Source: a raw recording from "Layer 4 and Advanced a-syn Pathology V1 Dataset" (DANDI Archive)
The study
Alpha-synuclein preformed fibrils, which seed Lewy-like aggregates, were injected into mouse primary visual cortex (V1). Neuronal calcium was imaged there in vivo, to follow layer 4 activity (Scnn1a-Cre:GCaMP8s mice, 3-6 months after injection) and advanced pathology (Thy1-jRGECO1a mice, 11-13 months).

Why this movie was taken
It is one of many recordings, a spontaneous activity run in live Scnn1a-Cre:GCaMP8s mouse 1151, 4 months after injection. The file does not say whether this mouse received fibrils or was a control. Two-photon imaging of GCaMP8s, mainly in layer 4 excitatory neurons; it brightens when they fire and does not label aggregates. Left: fluorescence, fixed contrast. Right: same field, dF/F above each pixel's 30th percentile in this clip, 0% (black) to +89% (white); fine speckle is noise, embossed edges are tissue motion. Imaged at 10 Hz; raw frames 208-807 of 3000, four averaged per frame (0.4 s), 150 frames, 0-59.6 s of clip time. Averaging blurs fast events; steadily bright cells stay dark on the right. Rigidly aligned (largest shift 1 px); bleaching not corrected. Scale not recorded; orientation may be rotated or mirrored. The excerpt was not chosen for its content and may be uneventful.

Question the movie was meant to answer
Which cells, if any, change in calcium signal during a spontaneous run, when, how often, and are any changes shared between cells?

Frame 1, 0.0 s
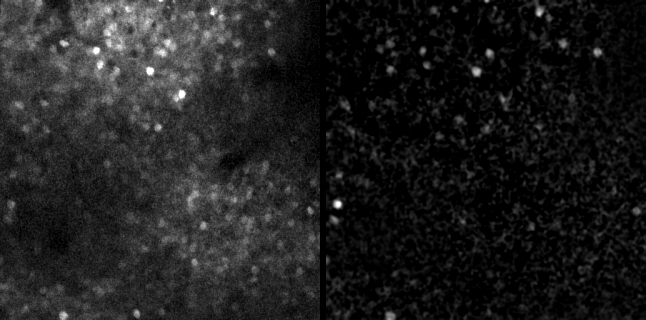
The tissue is layer 4 of mouse primary visual cortex, where excitatory neurons receive visual input from the thalamus and connect recurrently with one another before passing signals to upper layers. When one of these cells fires, calcium enters through voltage-gated channels, binds GCaMP8s and brightens it; the signal then fades as calcium is pumped out and the sensor releases it. This spontaneous run asks which neurons fire without a programmed stimulus, and whether they fire together. Alpha-synuclein seeding might alter that activity, but this mouse's treatment is unknown and aggregates are unlabelled.

The network is sparsely active at the start. Roughly a dozen scattered somata sit above their own low-calcium level, strongest in one cell at the edge of the imaged field and in a few within the densely labelled patch, while most other cells are near baseline. Having no earlier frame, I cannot tell whether these cells have just fired or are decaying from earlier spikes. One of the brightest somata shows only a V-shaped edge in dF/F, which could be slight tissue motion or a dimmer active neighbour pressed against it; another bright one shows almost no change, so its brightness probably reflects steady calcium or high sensor expression. The dark, poorly labelled bands are probably shadows of overlying blood vessels.

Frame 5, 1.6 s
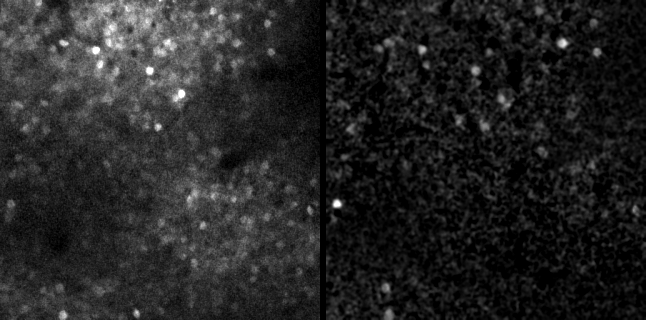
Individual layer 4 neurons are moving through their own calcium cycles, with no shared network event. Several somata active at the start are now losing calcium: two in the densely labelled patch and one near its margin fade over about a second, so these cells were probably decaying from spikes fired before or around the clip's start. Meanwhile a soma to one side of that patch and another within it become stronger. A cell in the sparsely labelled region far from the patch emerges around 0.8 s and keeps rising, and one or two faint somata appear only at 1.6 s. This staggered timing argues against a common drive here.

The cell at the edge of the imaged field stays high throughout. GCaMP8s usually decays within a fraction of a second to about a second, so this neuron is probably still firing, though display saturation could hide a partial decline. The V-shaped signal beside the bright soma grows from about 25% to 40% dF/F while the tissue holds still, which favours a real calcium rise in a dimmer neighbour over motion.

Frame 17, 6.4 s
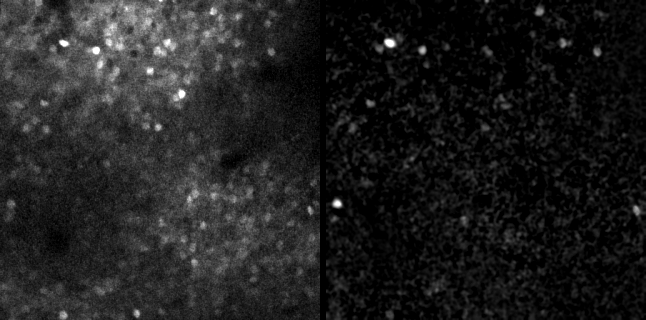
Two layer 4 neurons jump together, and one of them enters a strong, prolonged active episode while most of the network stays quiet. The first, on the flank of the densely labelled patch, is already moderately raised from the start, climbs from about 54% to 87% dF/F between 2.4 and 2.8 s and remains at the top of the scale at 6.4 s. Calcium from one brief burst should have fallen well before then, so it is probably firing repeatedly, though saturation hides individual events.

A nearby soma, also moderately active, jumps in the same step, from about 57% to 81%. It does not drop back quickly but declines gradually, still near 53% at 6.4 s, so its firing probably tapers rather than stopping. The tissue is still at that moment, so motion does not explain the shared jump. The pair may share an input or be connected, but one coincidence cannot separate that from chance.

Elsewhere, cells keep their own timing: a soma at the opposite edge of the field rises from about 2 s to over 60% by 4.0 s and stays raised, the far-off cell that had been rising is nearly lost by 2.4 s, and two stronger somata in and beside the patch fade between 1.6 and 3.2 s. The edge cell remains high. A faint new soma appears at 6.4 s.

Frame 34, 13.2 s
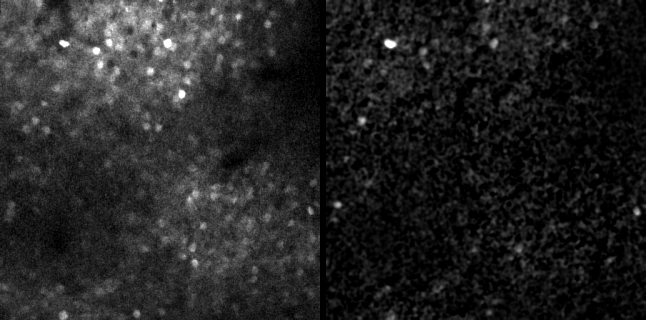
The two sustained neurons are now diverging. The flank cell stays at the top of the dF/F scale at every sampled time, about 10 s into its episode, which fits continued repetitive firing, although abnormal calcium retention cannot be excluded. The long-active edge cell holds until about 9.6 s, then weakens in steps to a modest level by 13.2 s. That is slower than sensor decay after a single burst, so its firing is probably tapering rather than stopping abruptly.

Other cells hand over activity without a shared onset. In a neighbouring pair near the flank cell, one soma gradually loses calcium while the other rises by 8.8 s, peaks around 10.8 s and fades by 13.2 s. Several somata on the patch's far side fade, whereas one within it brightens from 12.0 s and another outside it appears clearly at 13.2 s. A faint diffuse rise in the patch at 13.2 s could be neuropil activity, but motion or a baseline fluctuation is equally possible.

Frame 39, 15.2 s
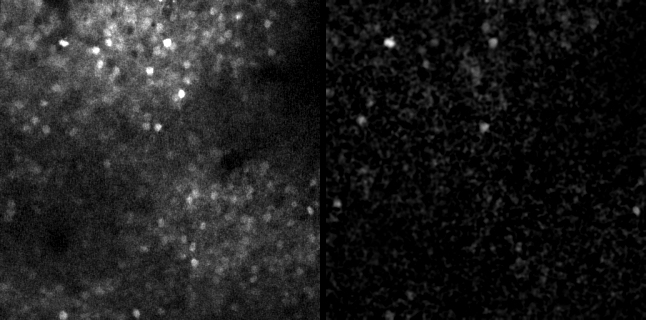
A neuron just outside the densely labelled patch fires again after several silent seconds, while the long flank episode begins to weaken. This cell was moderately raised early in the clip, until about 6 s, and sat at baseline from about 8.4 s. It is still near baseline at 14.0 s, rises within one sampled step to about 50% dF/F at 14.4 s, holds through 14.8 s and is only slightly lower at 15.2 s. This rapid onset fits a burst of spikes opening calcium channels, with some continued firing probably slowing the fall. Its immediate neighbour does not rise with it, so this is not a response shared by the pair.

The flank neuron fills the top of the dF/F scale until 14.4 s, then its saturated area shrinks by 15.2 s. Its firing is probably slowing and letting calcium clearance catch up, although calcium remains high.

Within the patch, a soma and its surroundings rise weakly from about 14.4 s, perhaps reflecting local neuropil input or slight focus drift. The broader haze noted at 13.2 s is gone by 13.6 s, so it was probably a motion or baseline fluctuation rather than sustained network activity.

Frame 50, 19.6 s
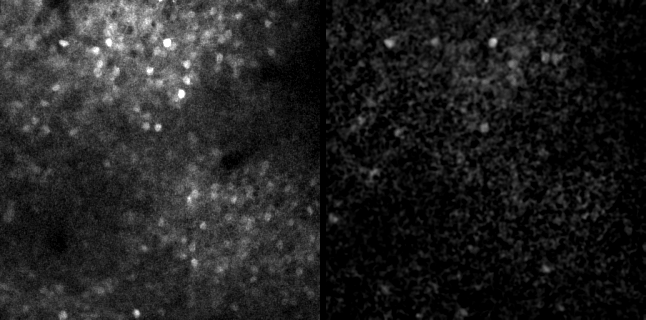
The flank neuron's episode finally winds down after about 15 s. It rebounds at 17.2 s and is still elevated at 18.0 s, so the weakening I noted at 15.2 s was not yet the end. Its dF/F then falls by 18.8 s and further by 19.6 s, though still above baseline, as expected if firing slows and calcium extrusion overtakes entry. The soma that fired at 14.4 s fades to a faint signal by 16.8-17.6 s, then recovers at 18.4 s and again at 19.6 s to roughly 70% of its first peak, so it probably fired further, smaller bursts.

Inside the densely labelled patch, a soma dims around 17.6-18.0 s and brightens again by 18.8 s, probably a second burst. A neighbour rises weakly from about 18.0 s, and two adjacent cells on the patch's far side appear by 19.6 s. Diffuse signal grows over the same interval, perhaps from shared local input to neuropil. However, it is weak and broad, so slight focus drift or a baseline shift could also produce it.

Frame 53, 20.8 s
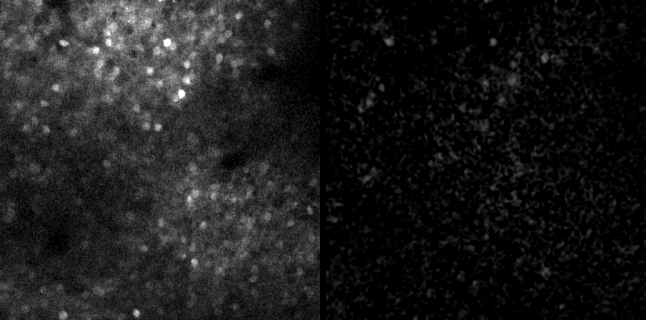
The network is settling back toward sparse activity, with no new strong burst. The flank neuron keeps losing calcium, falling in small steps to a weak but still visible dF/F by 20.8 s, and the patch soma that brightened again at 18.8 s fades alongside it. Both declines fit firing that has slowed or stopped, leaving extrusion to clear calcium. Of the two adjacent far-side cells, one persists while its partner sinks to near baseline, so even these neighbours do not stay matched.

The diffuse signal in the patch largely disappears by 20.0 s, and at 20.8 s dF/F is lower across nearly the whole field. That weakens the case for local neuropil input and favours a baseline or focus fluctuation, which may also exaggerate the final dimming of individual cells.

The neuron that fired at 14.4 s and its neighbour brighten together briefly at 20.4 s. Their similar one-sided edges and prompt loss point to tissue motion rather than paired firing.

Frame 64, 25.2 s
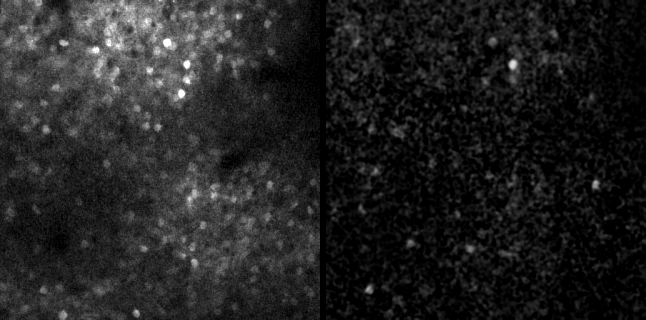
Layer 4 passes through a quiet spell, then individual neurons begin firing again at separate times. By 22.4 s no soma stays strongly elevated, so the long flank episode has ended without an obvious successor. A neuron in a sparsely labelled region far from the main patch then goes from near baseline at 23.2 s to a strong signal at 23.6 s. It holds through 24.4 s and is weaker by 25.2 s, as expected from a short spike burst followed by calcium clearance.

A soma at the patch margin rises more gradually, first visible at 24.0 s and strong by 25.2 s, probably as repeated spikes add calcium. Another neuron, on the opposite side of the field, begins to rise around 24.4 s and is clear by 24.8-25.2 s, alongside a few faint ones. These onsets fall within about 2 s but remain staggered, which again argues against one synchronous drive.

Diffuse dF/F in the patch bottoms out around 22.4 s and recovers by 25.2 s. Shared neuropil input remains possible, but a slow focus shift could equally do this and make weak somata appear or vanish.

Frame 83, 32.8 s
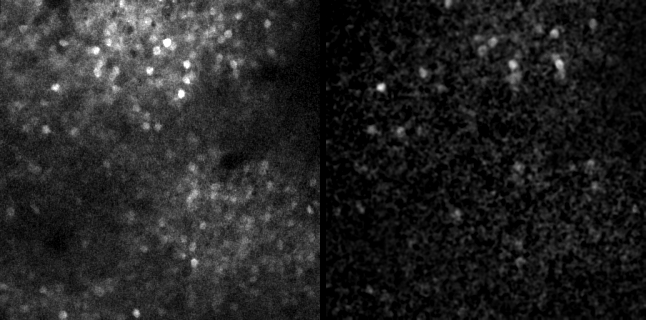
Layer 4 supports another prolonged single-cell episode, then several other neurons take over as it fades. The patch-margin soma that was strengthening at 25.2 s reaches about 80% dF/F at 26.4 s, drops to about 43% at 27.2 s, then climbs back to the top of the scale by 28.0 s and stays there through 30.4 s. It weakens by 31.6 s but is still well above baseline at 32.8 s. At least two bouts of repeated firing, rather than one steady train, would fit. Weak signal just beside it may come from a neighbouring soma or its own processes.

A nearby bright soma rises over about a second from 27.6 s, peaks at 28.8 s and is much weaker by 30.4 s. A burst fits; motion at 28.8 s may sharpen the peak, but it cannot account for the elevation in the frames on either side.

On the patch's opposite side, one neuron emerges by 27.6 s, fluctuates, then builds from about 22% at 29.6 s to over 60% by 32.8 s, suggesting accumulating spikes. Two cells near the patch's far edge are clear by 30.4 s, and another, with an elongated neighbouring signal, rises sharply by 32.8 s. More cells are now active, but their staggered onsets do not indicate one synchronous event.

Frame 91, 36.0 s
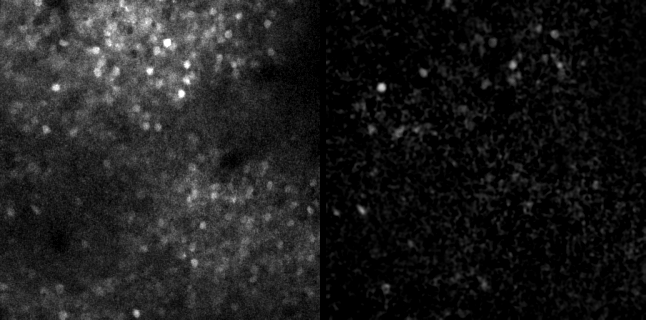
Activity narrows as one layer 4 neuron keeps firing and most recently active cells lose calcium. The neuron on the patch's opposite side that became strong by 32.8 s stays high through 36.0 s, so repeated spikes are probably still replacing the calcium it clears, although prolonged calcium retention is also possible. A soma nearby strengthens from 33.2 s, peaks around 34.8 s and is weak again by 36.0 s, fitting a separate, shorter burst.

The patch-margin neuron falls to a faint signal by 34.4 s and recovers slightly by 35.6-36.0 s, probably with a few further spikes. Its neighbour becomes relatively clearer as it fades, supporting a second cell there. The far-edge group declines, rebounds at 34.8 s and weakens again, but its changing outline leaves motion or overlapping cells possible.

In the sparse region, one small soma brightens at 34.0 s, then an elongated structure beside it from 34.8 s. A broad rise at 33.2 s is gone by 34.0 s and is not convincing network activity.

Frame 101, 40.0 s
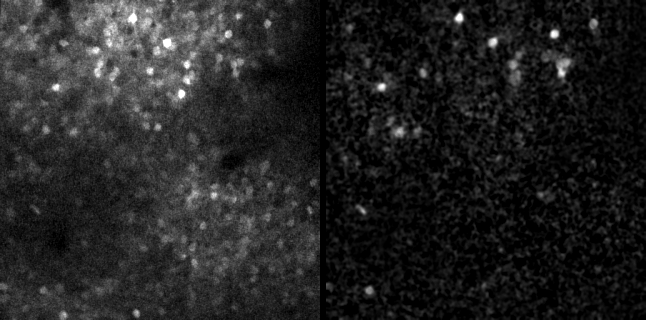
Layer 4 passes through another lull, then several neurons rise close together, the most clustered activity since the start. At 36.8-37.2 s few cells remain elevated, and even the long-active neuron dips before strengthening again by 38.8-39.2 s, probably as its firing slows and resumes. A soma nearby builds from 38.0 s and stays raised through 40.0 s. On the patch's far side, one neuron climbs from 38.0 s to a strong signal by 39.2 s, when the far-edge group also brightens abruptly.

By 40.0 s two more somata within the patch are strong: one was near baseline at 39.2 s, the other only faintly raised. The second has been bright in fluorescence for much of the clip, but its compact dF/F signal now favours a real calcium rise.

Shared recurrent or thalamic input could recruit these cells, although onsets still span about 2 s. Background dF/F also falls and then rises across the field, so a baseline or focus shift may exaggerate the weaker changes, but not readily the sharp single-cell jumps.

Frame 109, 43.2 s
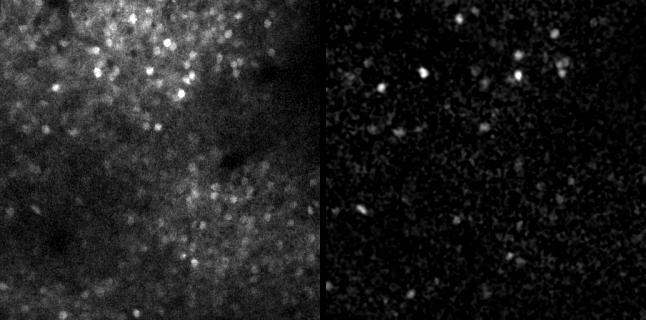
The cluster of activity does not build into a network event; it disperses cell by cell as new neurons take over. Of the two patch somata that were strong at 40.0 s, the one long bright in fluorescence fades by 41.2 s and is almost at baseline by 43.2 s. The other holds through about 41.6 s, then declines, suggesting it fired for longer before calcium clearance caught up.

Meanwhile, a soma near the patch's margin jumps from weak, blurred signal at 40.4 s to the top of the dF/F scale by 41.2 s, and another within the patch does so by 41.6 s. Both stay high through 43.2 s, so repeated spiking probably continues. The first cell's neighbour strengthens only modestly, and a soma farther off is clear only at 43.2 s, so recruitment remains staggered.

The long-active neuron stays elevated, while the soma near it weakens. An elongated structure in the sparse region brightens by 42.8 s, possibly a process or a cell partly in the focal plane.

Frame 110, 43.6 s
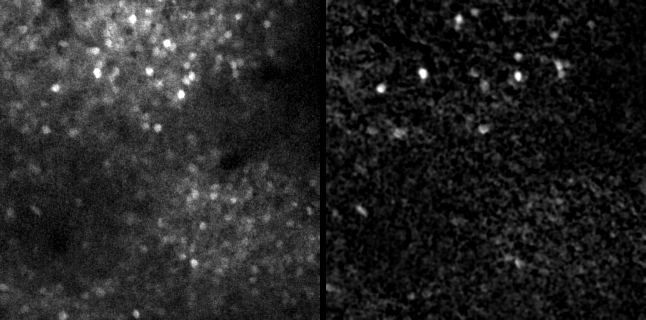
Calcium in the strongest layer 4 neurons holds steady, while much of the change elsewhere probably reflects a brief tissue or focus shift rather than new firing. Three compact somata in and beside the densely labelled patch remain strongly elevated, so their spiking probably continues, although 0.4 s is also short enough for calcium from earlier spikes to linger.

Several weaker somata far apart dim in this single step, including one beyond the patch's far side and small ones in the second, sparser cell cluster. GCaMP8s decay could account for individual losses. However, a small soma in that cluster also dims in raw fluorescence while its bright neighbour gains only a one-sided dF/F edge, which points to movement through the focal plane.

Weak, diffuse signal rises across the same cluster without any clear new soma. Shared neuropil input is possible, but the simultaneous motion signs make a focus shift more likely, so this is not convincing network activity.

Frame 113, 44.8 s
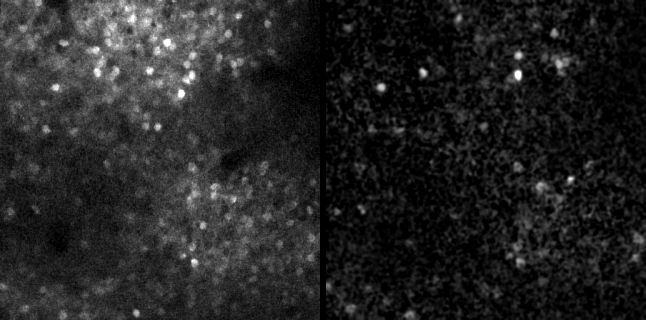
Activity begins to spread into the second, sparser cell cluster as some neurons in the dense patch lose calcium. In that cluster, one compact soma rises by 44.4 s and strengthens by 44.8 s, while a neighbour builds more gradually over the same steps. Several fainter somata, including two near the edge of the field, become clearest at 44.8 s. Shared local input could recruit them within about a second. However, diffuse signal returns there too, and other cells change visibility in raw fluorescence, so a focus shift may add to the weaker rises. The compact soma's stepwise gain is the best candidate for new firing.

In the dense patch, one of the three strong somata declines steadily, as calcium clearance overtakes entry. Another fades less, and the third stays high beside a neighbour that strengthens from 44.4 s, so firing probably continues in both. The cluster's diffuse rise at 43.6 s is largely gone by 44.0 s, supporting my earlier doubt that it was network activity.

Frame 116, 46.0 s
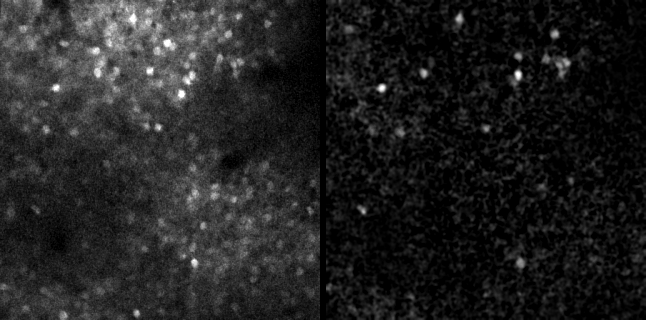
Recruitment in the second, sparser cluster is brief: most of its neurons lose calcium within about a second. The compact soma that looked like the best candidate for new firing is already weaker by 45.2 s and faint by 46.0 s, while its neighbour fades a little later. Two somata near the field's edge also sink to near baseline. These losses fit short bursts followed by calcium clearance, although the diffuse signal falls too, so a focus shift may have exaggerated both the rise and the fall.

One bright soma there behaves differently. Its earlier one-sided edge becomes a compact signal by 45.6 s and persists at 46.0 s, now favouring a real calcium rise. A small neighbour brightens only at 45.6 s.

In the dense patch, two strong neurons stay high, probably still firing, and another strengthens by 46.0 s. Weak, diffuse signal around the patch's sparser flank appears only then and remains ambiguous.

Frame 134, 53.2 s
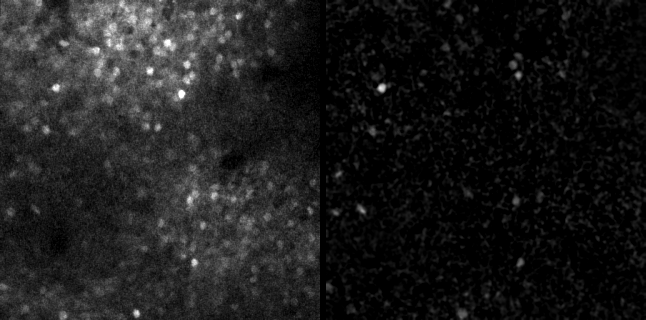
The dense patch stays active for several seconds, then most of its neurons lose calcium at their own pace while one keeps going. That soma, isolated on the sparser flank, is the same neuron that became strong by 32.8 s; it is high in every frame through 53.2 s, so it has been elevated for about 20 s and probably keeps firing, although slow calcium clearance is possible. A pair on the other side holds until about 49.2 s, then both fade gradually. Between them, the patch-margin soma that was active from 24 s fires again, going from about 11% to 49% dF/F at 51.2 s and staying raised at 53.2 s, so it does not follow their decline.

Other cells fire more briefly. An interior neuron jumps at 50.0 s, peaks at 50.4 s and fades within about 2 s. A margin soma and one near the patch's outer edge peak at 49.6-50.4 s; the outer one was strong at 40.0 s, so this is its second bout. All three are weak by 53.2 s. In the sparser cluster, a soma jumps at 47.2 s and weakens by 48.4 s, fitting a short burst; its bright neighbour rises from 48.0 s and peaks at 50.0 s.

The near-coincident peaks around 50 s could share an input, but the cells' onsets are spread over about 2 s. The far-edge group fades after 50.8 s. Diffuse signal also drops, so a baseline or focus shift may deepen this lull.

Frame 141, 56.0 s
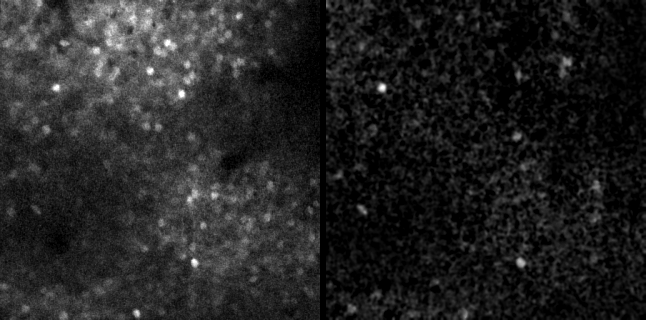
Layer 4 stays in its lull until the end of this interval, with a few neurons holding or regaining calcium independently. The isolated soma on the dense patch's sparser flank remains strongly elevated through 56.0 s, so it is probably still firing repeatedly, although slow calcium clearance remains possible. In the sparser cluster, a bright soma weakens by 54.0 s, then rebuilds to over 50% dF/F by 56.0 s, still below its 50.0 s peak, fitting resumed spiking. Two fainter somata there have faded by 54.0 s and do not recover with it.

The far-edge group re-emerges around 54.0 s and persists, while somata in the patch interior weaken. The elongated structure in the sparse region peaks between 54.0 and 55.2 s, so this cell or process again keeps its own timing.

From 55.6 s a compact soma between the two labelled areas starts to rise and is clear at 56.0 s, and one in the sparser cluster's outer part rises in the same two steps; both may have just fired. Diffuse signal rises across much of the field at the same moment, as it did briefly at 54.4 s, so a focus or baseline shift could contribute, and the cluster's other faint spots are weak evidence of recruitment.

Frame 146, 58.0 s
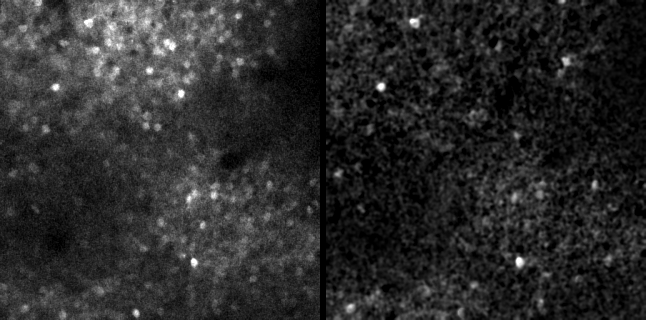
Layer 4 now shows its densest run of onsets so far. Of about 100 tracked somata, roughly 14 begin to rise within 56.0-57.6 s, more than independently timed cells would be expected to give by chance. Most lie outside the dense patch, in the sparser tissue and the second cluster. Three widely separated ones are sharp: the soma between the two labelled areas peaks at 56.4 s and fades by 57.6 s, a distant soma near the field's edge jumps at 56.4 s, and another in the cluster's outer part climbs to a peak at 56.8 s. Shared input could recruit them, but dimmer tissue brightens broadly while parts of the dense patch lose signal, as a focus shift would also do, so the weaker rises are uncertain. The elongated structure in the sparse region loses signal steadily.

The sparser cluster's bright soma stays elevated and is strongest at 58.0 s, so it probably keeps spiking. Its small neighbour appears only around 57.2-57.6 s.

At 58.0 s a dense-patch soma goes from near baseline to strong in one step and brightens in raw fluorescence, and a far-edge soma that was already moderately raised roughly doubles in the same step, fitting new bursts in both. The isolated flank neuron remains high throughout.

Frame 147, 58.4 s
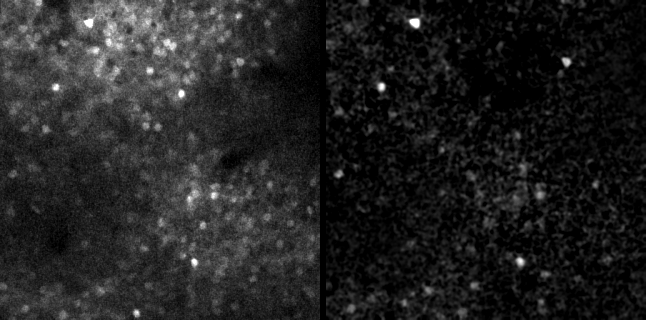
Two layer 4 neurons gain calcium while the tissue around them dims. The dense-patch soma recruited at 58.0 s climbs further to the top of the dF/F scale and brightens again in raw fluorescence. Its calcium has now risen over two successive steps, so it probably fired a burst that continued past onset. The far-edge soma that jumped in the same step at 58.0 s also strengthens a little and sharpens in both views. Its immediate surroundings darken at the same time, so a general baseline rise cannot explain the gain. The two cells started together to within 0.4 s, which could mean shared input, but one coincidence during a generally busy spell is weak evidence.

In the sparser cluster, the bright soma weakens slightly but stays high, and two smaller somata fade while another between them holds. Diffuse signal drops there and across much of the field, favouring a focus or baseline shift over neuropil input at 58.0 s and possibly exaggerating those losses. The isolated flank neuron remains elevated, slightly weaker, so its firing may be slowing.

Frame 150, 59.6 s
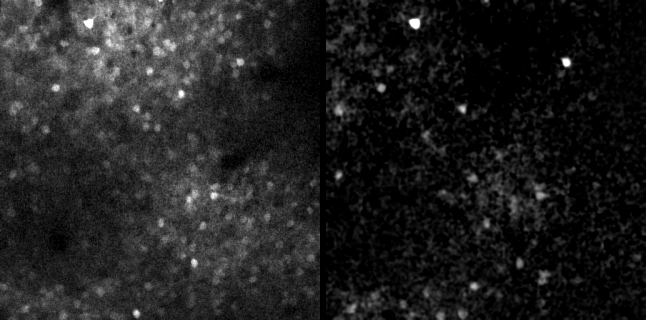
Layer 4 ends the clip with activity still passing between individual neurons. The recruited dense-patch soma stays at the top of the dF/F scale, and the far-edge soma climbs to join it by 59.2 s, so both probably keep spiking. The isolated flank neuron declines from 58.8 s to just under 50% dF/F, about 28 s after its episode began; it is winding down but still above baseline. The sparser cluster's bright soma also fades stepwise as calcium clearance overtakes entry.

A soma at the dense patch's margin builds from faint at 58.8 s to clear by 59.6 s in both views, fitting accumulating spikes. Several somata in and below the sparser cluster are raised, but diffuse signal rises around the cluster while part of the dense patch darkens, so neuropil input or a focus shift may contribute.

Across this minute, firing was sparse and mostly staggered, mixing short bursts with episodes of many seconds. The onsets from 56 to 59 s were the best candidate for shared drive, more clustered than those near 40 s, though a focus shift may have added to them; nothing here can be attributed to alpha-synuclein.

